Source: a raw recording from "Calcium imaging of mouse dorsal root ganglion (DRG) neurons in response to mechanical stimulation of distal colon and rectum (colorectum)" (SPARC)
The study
The authors remove the mouse colorectum with its spinal nerves and T12 to S1 DRGs still attached, keep it in warm Krebs solution, and image neurons while stimulating the colorectum mechanically (distension, mucosal shear) and then chemically. VGLUT2 sensory neurons express GCaMP6f (brighter when calcium rises).

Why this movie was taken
It is one of many routine recordings made to map which DRG neurons respond to colorectal stimuli; nobody chose it for what it shows. It is the L1 DRG of a female, 18.5 weeks, zymosan group (not explained in the record). The stimulus, read from the file name, is probably graded distension, 15 to 60 mmHg; onset times are not recorded. Widefield, 175 frames, 0 to 34.8 s, one kept in 12 of 2100, so brief events can be missed. Scale unknown. Top: fluorescence as deposited, reduced in size. Bottom: same field, aligned, each spot's rise over its baseline relative to its surroundings (black none, white 4%), lightly smoothed; it hides field-wide changes, and movement, focus shifts or debris can light it up. Rings or crescents there are probably dust. Few neurons in a ganglion serve the colon.

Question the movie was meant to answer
Do any neurons in this ganglion change their calcium signal during colorectal distension, and if so where and when?

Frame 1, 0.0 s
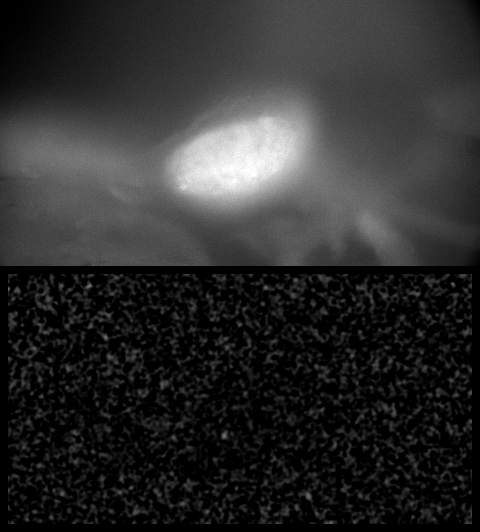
The bright oval body is the L1 dorsal root ganglion, where the cell bodies of sensory neurons are packed together with satellite glia. The paler bands leaving its two ends are probably its root and spinal nerve. Each neuron sends one axon branch to the periphery and another to the spinal cord. In colonic afferents, stretch of the gut wall opens mechanically gated channels at the endings, and spikes travel up the nerve. When spikes invade the cell body, voltage-gated calcium channels open, and GCaMP6f in the VGLUT2 neurons brightens within a fraction of a second, then fades more slowly as calcium is cleared. Distension should therefore pick out the few L1 neurons that serve the colon, with higher-threshold cells joining at higher pressures.

At this moment the ganglion looks largely at rest. Its strong glow is resting GCaMP6f fluorescence plus tissue autofluorescence, blurred together from many cells at different depths, so it does not itself indicate firing. The relative-change map shows mostly fine noise inside and outside the ganglion. One small spot within the ganglion sits slightly above baseline; it could be a neuron with modestly raised calcium, perhaps spontaneously active, but a single frame cannot separate that from noise. Whether pressure is already applied is unknown.

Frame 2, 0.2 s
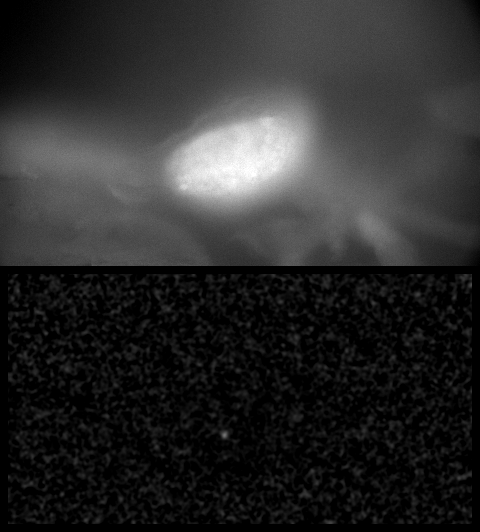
One neuron in the ganglion probably already has raised calcium as the recording begins. The small spot noted earlier is still there, in the same place within the central part of the ganglion and about as strong, roughly 2% above its baseline, while the flicker around it has changed pattern and weakened. That makes random noise a less likely explanation, although smoothing could carry some signal from one frame to the next.

Because the spot shows no clear rise or fall over 0.2 s, the cell may be firing at a low rate, or calcium from spikes before the recording may still be clearing; pumps and buffers in a large cell body can take seconds to do this. A fixed speck or slight focus difference remains possible. With no visible onset and unknown stimulus timing, this signal cannot yet be tied to distension. No other neuron stands out.

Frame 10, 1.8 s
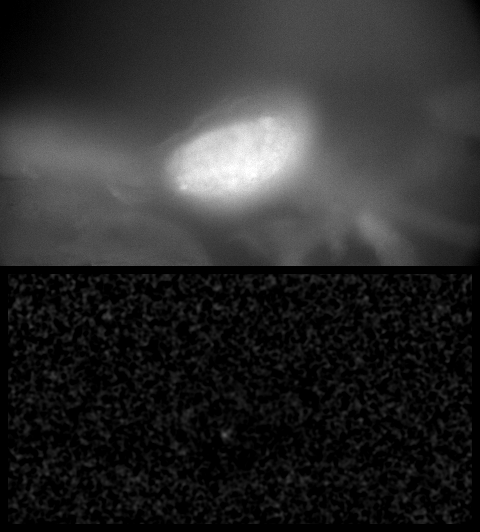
The candidate neuron probably keeps firing, but a little more slowly. Its spot stays in the same place in the ganglion and slips from just under 2% to about 1.4% above baseline, mostly within the first 1.4 s, and then stops falling. In other recordings from mouse DRG cell bodies, GCaMP6f usually returns to baseline within 1 to 2 s of a spike (PMC6513768). A cell that had fallen silent before the recording should therefore be nearly dark by now, so losing only about a quarter of the signal fits continued calcium entry better. Unusually slow removal by pumps and mitochondria in this cell body remains possible.

The fall is small, but the ganglion stays still and in focus throughout, so movement is unlikely to have caused it. No other neuron rises above the flicker, so there is still no sign of colonic afferents being recruited; either effective distension has not begun or no visible L1 cell responds to the current pressure.

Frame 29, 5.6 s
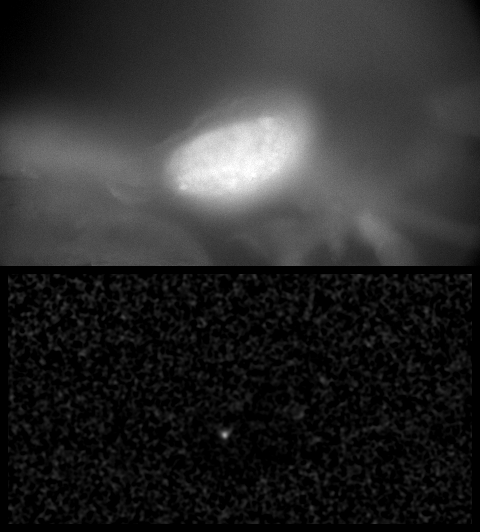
The candidate neuron has taken up more calcium, probably because it is firing faster. Its spot, fixed in place within the ganglion, climbs from about 1.4% above baseline at 1.8 s to over 3% by 4.0 s, stays there to just past 5 s, then eases to about 2.7% at 5.6 s.

A single burst would lift GCaMP6f within a fraction of a second. A climb over about 2 s instead suggests repeated spikes, each adding calcium faster than the cell body can remove it. The small late drop could mean that firing is slowing, but it is too brief to call a recovery.

A gut-wall stretch receptor could behave this way as pressure rises, but spontaneous firing fits as well. The ganglion shifts by a few hundredths of a cell's width between about 4.2 and 5.8 s, perhaps tugged through its nerve. This comes after the climb is complete, so movement does not explain the rise, and no other cell clearly brightens.

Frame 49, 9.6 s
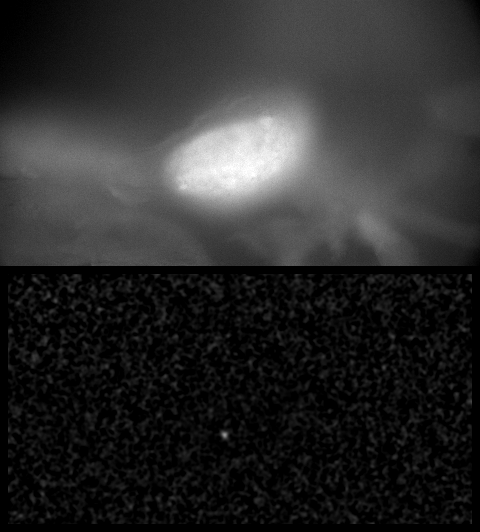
The candidate neuron holds its calcium high for about 4 s, probably because it keeps firing often enough for entry to roughly match removal. Its spot stays in place at around 2.5 to 3% above baseline through 8.2 s, then eases to about 2.3% by 9.6 s.

GCaMP6f alone would fade well within this time after a single burst, so the plateau points to continuing spikes, although slow clearance from a heavily loaded cell body could help prolong it. The late easing would fit a falling firing rate, as when a stretch receptor adapts to held pressure, but it is small.

A second cell body close by rises by just under 1% at 7.4 and 7.6 s and is back within the flicker at 7.8 s. That is more than comparable patches of quiet ganglion show, so it may report a spike or two, but it is too small and brief to establish firing. A faint, diffuse patch near one end of the ganglion comes and goes at about the level of the noise. If pressure is rising, clear recruitment of further cells has not followed. Spontaneous firing remains equally possible.

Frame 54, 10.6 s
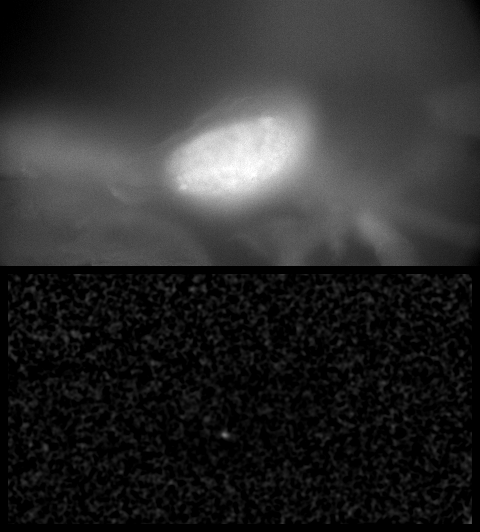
The candidate neuron's calcium is probably falling because it is firing more slowly, so removal now slightly outpaces entry. Its signal slips from about 2.3% to just under 2% above baseline, mostly between 9.8 and 10.2 s, and then roughly levels off. This extends the easing noted at 9.6 s. If spiking had stopped outright, GCaMP6f would probably keep falling rather than level off, so a reduced firing rate fits better, though slow clearance from a loaded cell body remains possible.

A stretch receptor adapting to held pressure could do this, but so could a fluctuation in spontaneous firing. The ganglion shifts by a few hundredths of a cell's width as the spot becomes slightly elongated at 10.6 s, too little to account for the decline before it.

A faint spot, a little under 1%, appears beside it in the last frame, where a nearby cell body flickered at 7.4 s. It could be a second neuron beginning to fire, but one time point during a small shift cannot show that.

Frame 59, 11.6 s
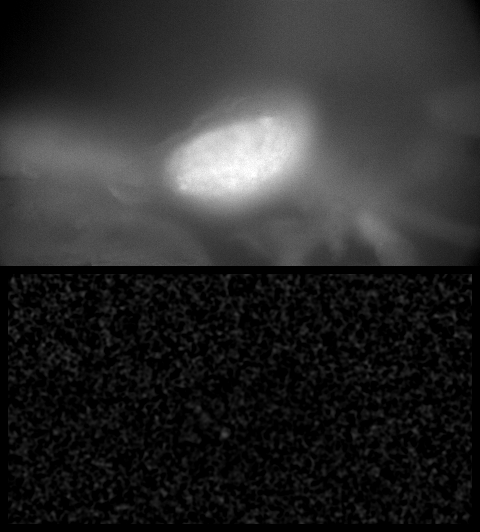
The candidate neuron is now removing calcium faster than it enters, probably because its firing has slowed further or stopped. Its signal holds near 2% above baseline until about 11.0 s, then sinks to a little over 1% by 11.6 s, its lowest level since the recording began. The levelling off I noted at 10.6 s was therefore only brief, which weakens my case for continued firing at a reduced rate.

The fall from the plateau has taken about 3 s, longer than the 1 to 2 s in which GCaMP6f usually recovers in DRG cell bodies (PMC6513768), so dwindling spikes, or slow pumps and mitochondria, probably set its pace. A stretch receptor would usually fire more as pressure rises, so this decline better fits adaptation to a held pressure, release of pressure, or the end of a spontaneous bout.

Beside it, the faint spot that appeared at 10.6 s keeps its place for the whole second at about 0.6 to 0.8%. That persistence makes noise unlikely; a second neuron is probably firing sparsely while the first falls quiet.

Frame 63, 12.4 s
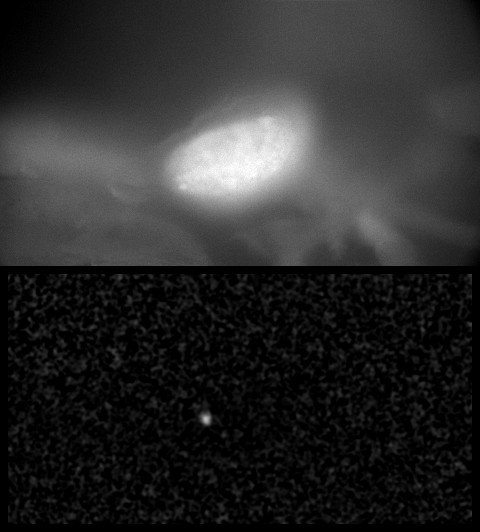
The second neuron, right beside the first, now fires strongly. After a second or so of faint signal, its calcium climbs steeply from about 0.6% above baseline at 11.6 s to nearly 3% at 12.4 s, while the first cell's signal sinks close to the noise. Both are visible in separate places around 11.8 to 12.0 s, so this is a different cell rather than the first one shifting.

A climb over about 0.8 s fits a short train of spikes, each adding calcium, better than a single spike. A higher-threshold colonic afferent could join like this as pressure rises while the first adapts, but independent spontaneous firing is equally possible without stimulus times. The ganglion also shifts very slightly at about 12 s, which might mark a change in gut pressure; the shift is far too small to create the signal. The first cell's latest dimming may be slightly exaggerated, because the map measures it against surroundings that include the brightening neighbour.

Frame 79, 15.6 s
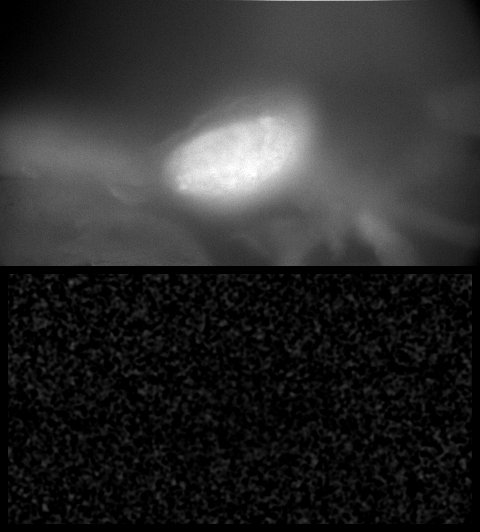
The second neuron probably fires repeated spikes or brief bursts for about 2 s, then stops, and its calcium returns almost to baseline. Its signal peaks three times, slightly less than 1 s apart: near 3.5% above baseline at 12.6 s and again at 13.4 s, then about 3% at 14.6 s, with falls to roughly 2.5% between them. These swings exceed the background flicker, so each rebound probably reports fresh calcium entry from new spikes. It then drops to just under 2% at 15.0 s and below 1% by 15.6 s. The ganglion's fine texture stays sharp, making focus loss a less likely cause.

This roughly 1 s recovery matches the 1 to 2 s usual for GCaMP6f in mouse DRG cell bodies (PMC6513768), so this cell body clears calcium normally. If its neighbour does too, that first neuron's slower decline probably reflected dwindling spikes more than slow pumps.

The first neuron stays quiet. A faint spot of about 1% appears at the ganglion's margin for half a second near 14.4 s, too briefly to establish another active cell. Adaptation, release of pressure or the end of a spontaneous bout could each explain the stop.

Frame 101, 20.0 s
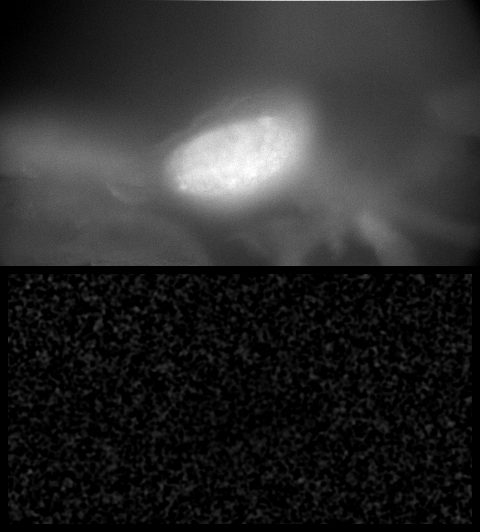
Both neurons stay quiet for more than 4 s, with calcium at rest as far as this map can show. Neither cell's position rises above the roughly 1% flicker from 15.6 to 20.0 s, and no other neuron joins. The ganglion's fine texture stays sharp, so loss of focus is unlikely to be hiding a response as strong as the earlier ones. Isolated spikes could still go undetected, because each may add too little calcium to stand out or may fall between kept frames.

This lasting return to baseline argues against the fixed speck I considered for the first cell. Higher pressure should usually drive stretch-sensitive afferents harder, so the shared silence is not what a continuing rise would predict if these cells serve the colon. Released pressure, or a hold to which they have adapted, fits better. Unrelated spontaneous bouts that simply ended fit equally well.

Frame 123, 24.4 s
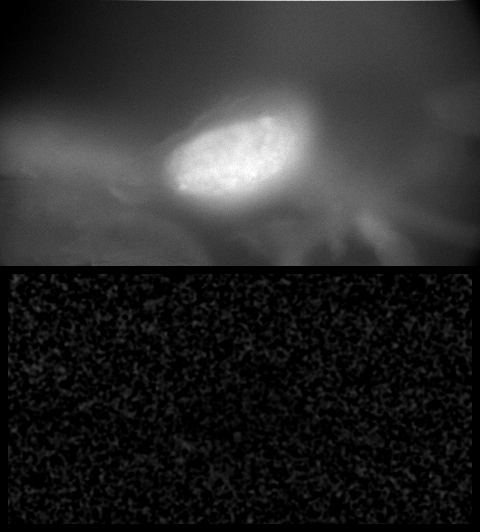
Both neurons remain at resting calcium, and no other cell body in the ganglion clearly begins to respond. From 20.0 s until about 23.6 s nothing rises above the flicker and stays in place. The flicker is weakest over the bright ganglion itself, so a response like the earlier 3% ones should have been easy to see there. The second cell has now been quiet for almost 9 s and the first for about 12 s, several times longer than either took to recover, so calcium clearance is long finished and any remaining firing must be sparse.

From about 23.6 s a broad, faint patch of roughly 0.6% appears near one end of the ganglion and holds its place. It could be weak activity in deeper, blurred neurons, but the ganglion also shifts slightly at about that time, which at such a bright end could produce the same thing.

If the two earlier cells serve the colon, a new and higher pressure step would usually drive them again. Their silence therefore fits either no effective step here, or cells whose firing was spontaneous or serves another tissue.

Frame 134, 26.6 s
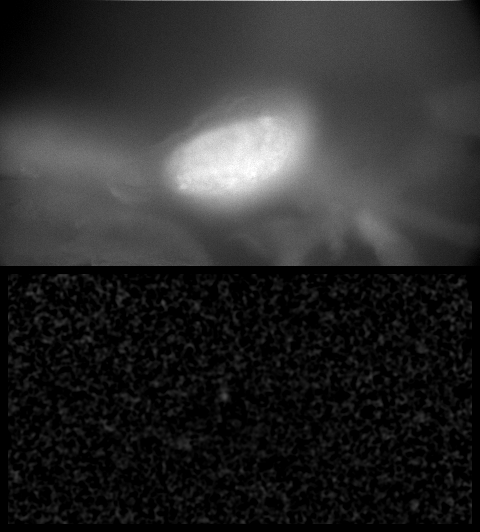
A neuron midway along the ganglion, near its edge, may be starting to fire after the long silence. A compact spot there is barely above the local flicker at 26.2 s but reaches a little over 1% above baseline at 26.6 s. A rise this quick fits calcium entering with one or a few spikes, since GCaMP6f responds within a fraction of a second. It lies several cell widths from both earlier neurons, so it is a third cell and not one of them restarting. So far it is clear at only one time point.

Near one end of the ganglion, the broader patch stays at roughly 0.7 to 0.9%. It could be weak activity in deeper, blurred neurons, but a slight tissue shift at that bright end is equally plausible, and the ganglion does move by a few hundredths of a cell's width near 24.8 s.

A new pressure step could recruit this cell, as could a spontaneous bout; one weak onset cannot separate them.

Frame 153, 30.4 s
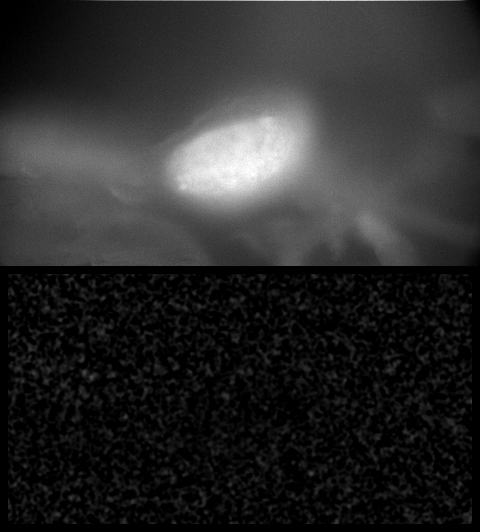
The neuron near the ganglion's edge probably stays weakly active for almost 4 s, then falls quiet. Its spot keeps its place from 26.6 to 29.6 s at between about 1 and 1.5% above baseline, weakens to about 1% at 30.0 s and is close to the flicker at 30.4 s. This persistence makes the single-frame noise I allowed for at 26.6 s unlikely. GCaMP6f would largely fade within that time after one spike, so a few sparse spikes fit better, each topping up calcium; the signal is less than half that of the earlier bouts.

The ganglion sits slightly displaced from 24.8 s and moves back at about 29.8 s. The spot appears almost 2 s after the first movement and outlasts the second by about half a second, so the shift does not explain it well. The broader patch at the ganglion's end, which also lasts to just past 30 s, began closer to such shifts and may be an edge effect.

The second neuron's cell body flickers to about 0.8% at 29.4 to 29.6 s, just as the ganglion moves, so I do not count it as firing. Weak activity in a single cell like this does not look like strong recruitment by rising pressure.

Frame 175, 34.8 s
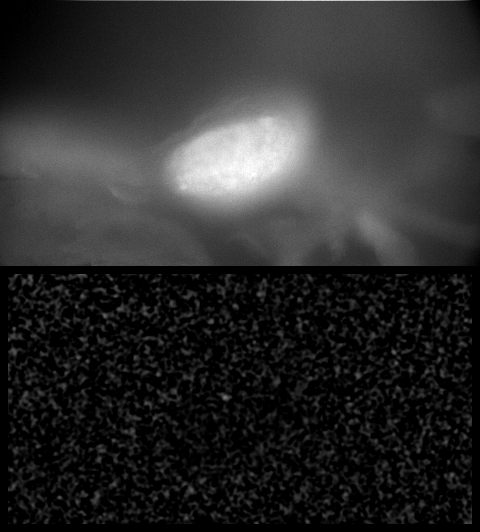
The ganglion is mostly quiet in this last interval, and the neuron near its edge probably takes up calcium again just as the recording ends. Its spot is within the flicker at 30.8 s, rises faintly to just under 1% near 33 s and sinks again, then climbs over the last 0.4 to 0.6 s to nearly 2% above baseline at 34.8 s. A few new spikes could do this. The flicker strengthens in the final frame even outside the ganglion, probably because smoothing has fewer frames to work with at the end, so the last value is uncertain, but the rise has already begun by 34.4 to 34.6 s in the same place. No other cell rises above the flicker.

Overall, two neighbouring neurons probably fired, one until about 12 s and the other faintly from 10.6 s and strongly from about 12 to 15 s, and a third, weaker cell near the edge was probably active late. That sparse activity fits a ganglion with few colonic afferents, but without stimulus times it cannot be separated from spontaneous firing. No progressive recruitment like that expected from rising pressure is clear.

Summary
Sensory neurons of the L1 ganglion carry spikes from peripheral endings toward the spinal cord. Spikes invading the cell body open voltage-gated calcium channels, so GCaMP6f brightens with firing and fades as calcium is cleared, usually within 1 to 2 s in mouse DRG cell bodies (PMC6513768). Here most of the ganglion showed no detectable local change, and two neighbouring neurons probably fired in turn. The first already had raised calcium at 0 s, dipped to about 1.4% above baseline at 1.8 s, climbed to over 3% by 4.0 s, held about 2.5 to 3% to 8.2 s, then declined into the noise by about 12.4 s. That climb and plateau suggest sustained spiking. The second was faintly raised from 10.6 s, climbed steeply from about 11.8 s, peaked near 3.5% at 12.6 and 13.4 s and about 3% at 14.6 s, and recovered by about 15.6 s, suggesting repeated spikes or bursts. Both then stayed essentially quiet. A third, weaker cell near the ganglion's edge was probably active at 1 to 1.5% from 26.6 to about 30 s, and again as the recording ended.

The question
The movie answers this partly. Two neurons in the central part of the ganglion probably change their calcium: one from the start until about 12 s (clearest at 4 to 5.6 s), the other faintly from 10.6 s and strongly from about 12 to 15 s (clear at 12.4 s). They occupy separate places, and both are visible around 11.8 to 12.0 s. The 20.0 s frame shows neither active. The edge cell at 26.6 to 30 s and from 34.4 s is weaker but stays in place, well above what quiet parts of the ganglion show. Whether distension caused any of this cannot be settled, because pressure timing is not recorded and the first neuron's onset precedes the recording. One clue is that the whole ganglion shifts minutely near 5, 10.6, 12.2, 16.8, 18.4, 23.6, 24.8 and 29.8 s. Those times bracket four windows of about 5 s, like the four 5 s pressure steps published for a similar preparation (PMC6513768), so they may mark the steps; this is a guess. If so, the first neuron's climb came before the first step, the second's main bout began with the second step but was not repeated at higher pressures, and the edge cell joined during the last. None of the three would follow pressure as an ordinary stretch receptor should, which favours spontaneous firing for the first two. The map would also miss a rise shared across the ganglion.

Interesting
1. The second neuron's calcium first rose at 10.6 s, while its neighbour's was already falling, and surged as the neighbour fell quiet. They could have different pressure thresholds, or interact: in other work on mice, colonic inflammation increases gap-junction coupling among satellite glia and makes DRG neurons more excitable, and gap-junction blockers reverse this (PMC4602093). Coincidence is equally plausible from one handover. Repeated distensions synchronised to pressure, with and without a gap-junction blocker, would test this.

2. The first neuron showed a climb over about 2 s and a plateau, the second a faster response with three peaks slightly less than 1 s apart. They may be slowly adapting and bursting afferent types, or handle calcium differently. I am fairly confident of the difference, not its cause. Recording spikes from their axons during identical pressure steps would separate firing from clearance.

3. The first neuron was active from the opening frame. This could be ongoing firing, perhaps sensitised by zymosan, a yeast-derived inflammatory agent; without a control or pre-stimulus baseline this is speculation. Longer unstimulated recordings in zymosan and control mice, with retrograde labelling from the colon, would test it.

